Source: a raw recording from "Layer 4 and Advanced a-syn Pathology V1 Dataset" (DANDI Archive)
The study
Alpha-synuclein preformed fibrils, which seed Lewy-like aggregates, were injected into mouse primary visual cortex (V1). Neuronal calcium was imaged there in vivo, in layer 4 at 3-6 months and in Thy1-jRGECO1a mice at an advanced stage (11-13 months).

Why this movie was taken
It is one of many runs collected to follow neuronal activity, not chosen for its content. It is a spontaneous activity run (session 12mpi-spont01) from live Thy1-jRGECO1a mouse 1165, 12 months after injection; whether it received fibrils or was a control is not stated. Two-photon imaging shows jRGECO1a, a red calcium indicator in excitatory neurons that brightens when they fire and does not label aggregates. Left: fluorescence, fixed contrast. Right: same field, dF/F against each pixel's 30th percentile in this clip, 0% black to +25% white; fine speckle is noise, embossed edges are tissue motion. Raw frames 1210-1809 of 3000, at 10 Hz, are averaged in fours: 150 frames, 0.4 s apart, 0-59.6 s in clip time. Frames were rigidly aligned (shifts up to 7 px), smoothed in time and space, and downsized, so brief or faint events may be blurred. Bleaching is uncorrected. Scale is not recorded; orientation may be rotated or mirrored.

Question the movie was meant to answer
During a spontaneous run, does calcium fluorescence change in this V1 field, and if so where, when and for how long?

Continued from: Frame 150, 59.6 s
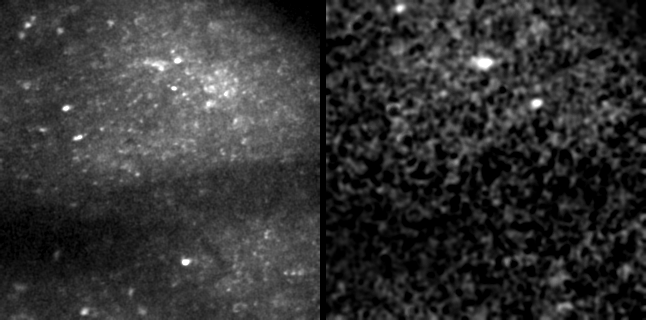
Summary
Excitatory neurons in this V1 patch fire without a programmed stimulus. Spikes admit calcium, jRGECO1a brightens, and buffers and pumps restore baseline. Single cells or small groups brighten in turn, usually for about 0.4 to 2 s, and many sites are used repeatedly. The ring-shaped soma is active at 0 s, 33.2–34.0 s and 44.0–44.8 s, and weakly at 18.8–20.0 s. Modest shared bouts, probably common synaptic input, appear at 4.8–5.2, 8.4, 14.0–14.8, 18.4, 33.2, 44.0 and 58.4–58.8 s; they are mostly confined to the upper neuropil. Lulls come at 16.8–17.6, 21.2–21.6, 45.2–46.8 and 52.4–54.4 s. Broad rises around 1.2, 10.8, 23.6, 25.6, 38.4 and 48.8 s instead reach the vessel shadow and lower tissue, with blurred puncta or paired edges, so displacement probably dominates, though arousal could add neuropil calcium. Some foci outlast that motion, notably in the lower neuropil (24.4, 38.8 s) and outer upper field (25.2, 49.6 s). The clip ends with a sustained focus on the bright streak and a recurring one at the edge of the bright neuropil cluster.

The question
Partly answered. Fluorescence does change, most convincingly in scattered compact foci, more often in the upper neuropil than below the vessel shadow, where detection is poorer. The ring-shaped soma at 33.2–33.6 s, the cells at 44.0–44.4 s, the outer upper focus at 48.8–50.0 s and the streak focus at 58.4–59.6 s show this best; 46.4 s shows the quiet state. Most foci last under about 2 s, but four-frame averaging and smoothing blur onsets and may hide brief events. Field-wide changes are not a clean measure of firing because motion and focus accompany many. One minute from one animal of unknown treatment says nothing about synuclein's effect.

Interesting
1. Two foci along the bright streak rose together at 33.2, 42.0, 55.2 and 58.4 s, and correlate (r about 0.5) more than nearly all random neighbouring pairs here (95% below about 0.2). Yet the outer one rose alone at 36.0 s and the inner one outlasted it at the end. They could be a local group sharing input, or compartments of one dendrite. Confidence is moderate for repeated activity, low for a group. A z-stack, plus motion-corrected correlations across all 3000 frames against shuffled data, would test this.

2. A probable soma in the outer upper field rose in four movement episodes (11.2, 25.2, 38.4 and 49.2 s), three of them with a focus in the lower neuropil, but not in every one: the blur at 26.8 and 56.0 s left it quiet. Movement or arousal may recruit these cells. Confidence is moderate: allowing for sideways shift and blur does not remove the rises, but depth displacement could recur. Treadmill and pupil recordings, with a calcium-independent fluorophore to correct for motion, would test it.

3. The brightest compact spots showed little change apart from motion edges. They may be lipofuscin or indicator in lysosomes, which accumulates in Thy1-jRGECO1a mice (PMC6181368). Confidence is moderate that they are not firing somata, low on identity. Spectral or lifetime imaging, indicator-negative aged mice and LAMP1 staining would identify them; phospho-synuclein staining would test any link to pathology.

